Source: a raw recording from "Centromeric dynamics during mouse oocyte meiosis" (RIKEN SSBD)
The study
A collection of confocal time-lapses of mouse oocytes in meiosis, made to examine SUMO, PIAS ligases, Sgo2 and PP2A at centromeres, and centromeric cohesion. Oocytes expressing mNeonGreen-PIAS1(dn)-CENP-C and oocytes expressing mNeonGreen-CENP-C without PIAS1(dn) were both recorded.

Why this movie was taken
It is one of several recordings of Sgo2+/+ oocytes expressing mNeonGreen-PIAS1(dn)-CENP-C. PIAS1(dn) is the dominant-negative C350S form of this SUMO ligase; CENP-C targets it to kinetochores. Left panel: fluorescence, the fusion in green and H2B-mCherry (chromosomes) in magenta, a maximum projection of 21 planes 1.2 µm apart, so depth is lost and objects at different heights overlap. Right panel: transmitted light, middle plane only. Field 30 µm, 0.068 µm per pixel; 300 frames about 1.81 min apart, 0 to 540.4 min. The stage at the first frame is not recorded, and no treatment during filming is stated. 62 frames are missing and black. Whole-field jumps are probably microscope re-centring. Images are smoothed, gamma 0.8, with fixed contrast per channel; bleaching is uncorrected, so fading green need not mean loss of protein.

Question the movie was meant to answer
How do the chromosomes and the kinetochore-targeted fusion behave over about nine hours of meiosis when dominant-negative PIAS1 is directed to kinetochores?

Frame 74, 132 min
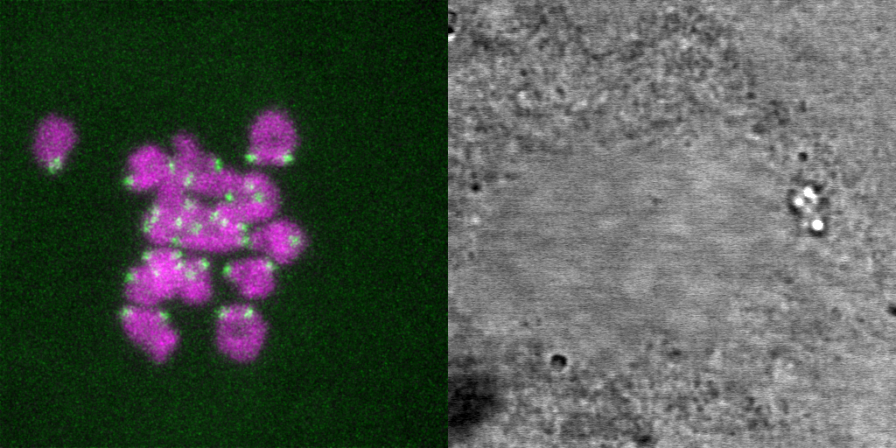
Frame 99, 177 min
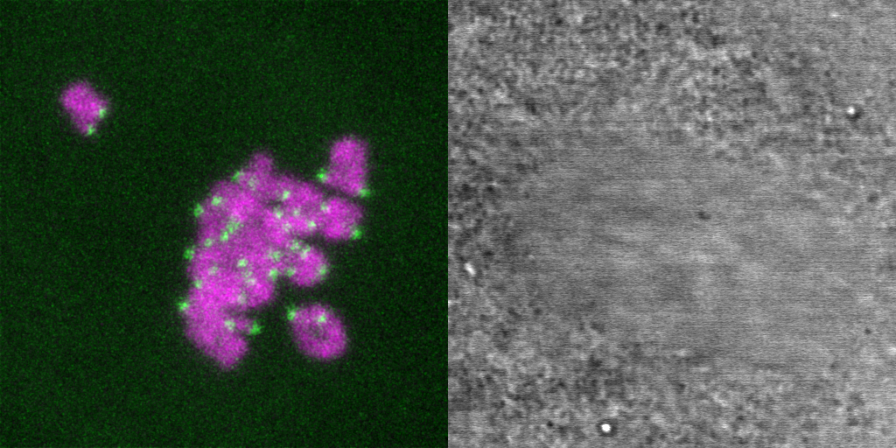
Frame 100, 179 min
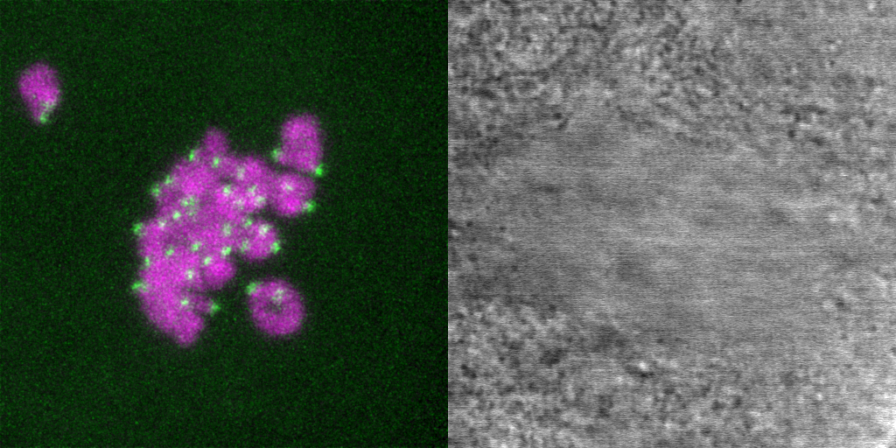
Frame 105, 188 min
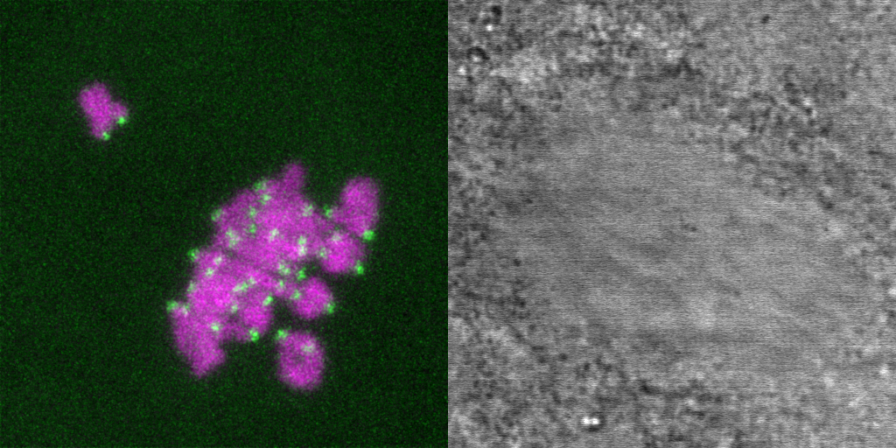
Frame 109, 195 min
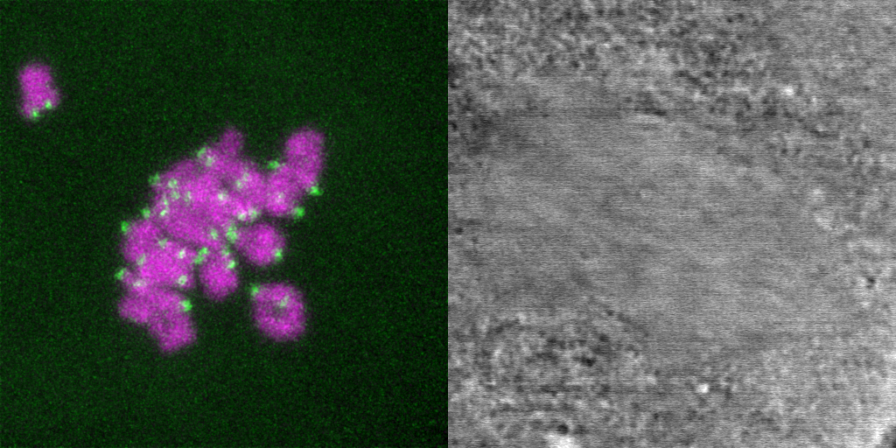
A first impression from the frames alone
Anaphase I starts with one bivalent still stranded, which then follows the oocyte's chromosome set. Frames: the outlier stays about 9-17 µm from the group's centre from 80 to 249 min. Its fusion foci lie together on the side facing the group. Anaphase starts at 248-249 min without it, and at 255-258 min it sits behind the oocyte's set. Knowledge: mouse oocytes tolerate a few misaligned chromosomes (PMC3898714). Inference: it is mono-oriented at or behind a pole, and its stable attachments may satisfy the checkpoint. If its homologues stay joined, the egg gains a chromosome. Inactive PIAS1 at kinetochores could weaken error correction or checkpoint signalling, but one oocyte cannot show this.

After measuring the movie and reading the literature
Egg cell divides with one chromosome pair stranded
In this mouse oocyte one paired chromosome stayed apart from the rest for almost three hours and the cell divided without waiting for it; one of the two other oocytes with the same altered protein that were seen to divide did so too, and no control oocyte was seen dividing, so the cause is untested and the event itself is of a kind already described.

The decisive comparison cannot be made: no control oocyte in the opened movies divides on film, and microtubules and checkpoint proteins were not imaged. What follows is a description with an inferred cause.

In meiosis I, the two homologues of each pair (a bivalent) should be pulled towards opposite spindle poles, which holds the pair on a central plate. In this oocyte one bivalent did not stay there. It was separate from the group in 74 of 74 readable frames from 80 to 248 min, 9.0-17.0 µm from the group's centre over the tracked period to 258 min, and still 11.3-12.5 µm away at 242-248 min. The other chromosomes separated at 248-249 min, and at 255-258 min it lay beside the set remaining in the oocyte. Projection can shorten such distances but not create them.

The kinetochore signal was on its group-facing half in 99% of frames, which suits attachment of both homologues towards one pole. Evidence against a steady attachment: only 63% of frames were within 45° of the group, and the signal turned to 85-105° at and after anaphase onset. Its place at the border of the clear spindle area was judged by eye. An unattached bivalent is therefore not excluded.

Two points change the first reading. Up to 67 min a bivalent was stranded on the right; it merged with the group, and one reappeared on the left by 80 min. One bivalent crossing is the simplest account, although black frames interrupt it. And homologues staying joined is unsupported: the film follows the polar body, and in L8 a stranded bivalent opened into a ring.

Three oocytes were seen to divide, all expressing PIAS1(dn)-CENP-C. L6 had one stranded bivalent and L8 two, on opposite sides in 10 of 15 readable frames before anaphase at about 45 min. L5 had none clearly off its plate. L7 did not divide, and a separate object appeared in 1 of 262 frames. Controls showed none in 222 and 3 frames, but did not divide. So 2 of 3 against no dividing control: an effect of PIAS1(dn) is neither shown nor excluded.

The event is of a known kind. The nearest paper opened, PMC3898714, says that meiosis I is unaffected by rare misaligned bivalents and that the checkpoint response is weak. PMC3220673 argues for a stronger checkpoint. The source paper was not found. What is left as new is a small uncontrolled count. Scoring stranded bivalents at anaphase in all recordings of both constructs would settle it.

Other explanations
1. PIAS1(dn) weakens error correction or the checkpoint (about 15% as a substantial contributor). For: 2 of 3 dividing oocytes had stranded bivalents, 3 bivalents in all. Against: L5 divided with none clearly off the plate (1.0 µm at most); L7 is aligned and did not divide. Needed test, a dividing CENP-C control, cannot be run here. 
2. Injection, CENP-C overexpression, imaging or handling (about 20% as contributor). Against: two CENP-C oocytes show no separate bivalent (0 of 222 and 0 of 3 readable frames), but neither divides. 
3. A bivalent unattached in the cytoplasm (about 20%). For: it sits at the edge of the clear zone and its foci rotate. Against: foci mostly face the group, and it probably crossed the group. Needs tubulin; not imaged. 
4. Projection artefact (under 3%). A projection can shorten a distance but cannot create one. 
5. Two different bivalents before and after 67-80 min (about 10%); changes the crossing, not the stranding. 
Contributors 1 and 2 can act together with the main explanation, so the figures do not sum to 100%.

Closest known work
Nearest: PMC3898714 (passages opened). It states that meiosis I is unaffected by rare achiasmatic chromosomes or misaligned bivalents, and that the checkpoint response to a few is weak, citing earlier work. Same: anaphase I proceeds despite a misaligned bivalent. Differs: no PIAS1(dn). Left as new: only that it occurs in 2 of 3 dividing PIAS1(dn)-CENP-C oocytes, without a control rate. Lane 2012, Kolano 2012 and Nagaoka 2011 were seen as titles in its reference list only. 
PMC3220673 (passages opened): a single bivalent can inhibit polar body extrusion; about 8 kinetochores discussed as a threshold. Speaks against easy tolerance; different system. 
PMC5222697 (abstract only): worm PIAS (GEI-17) acts in oocyte chromosome congression; holocentric ring complex. 
PMC11496499 (abstract only): Aurora-B SUMO-site mutation disturbs alignment in mouse oocytes; substrate, not PIAS at kinetochores.

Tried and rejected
- Projection, field jumps and averaging: distances were taken within single frames relative to the group, so jumps cannot create them; a maximum projection can only shorten them; smoothing acts over far less than 9 µm. Black frames could hide a brief return to the plate, but the object is separate in 74/74 readable frames to 248 min. 
- Late congression: rejected, 11.3-12.5 µm at 242-248 min. 
- Same side throughout: rejected. 
- Separate-object test on every readable frame: it finds the visible case in L6 and in L8 (15 of 15 readable frames before anaphase with an object over 3 µm off; in 10 of 15 on both the upper and lower sides, so two bivalents). L7 gives 1 of 262 (1.1 µm), L5 2 of 24 up to frame 36 (1.0 µm), control L5 0 of 222, control L1 0 of 3. 
- Not possible: anaphase rate in controls, microtubules, fate in the egg. Specks at the left edge at frames 197-212 cannot be identified.

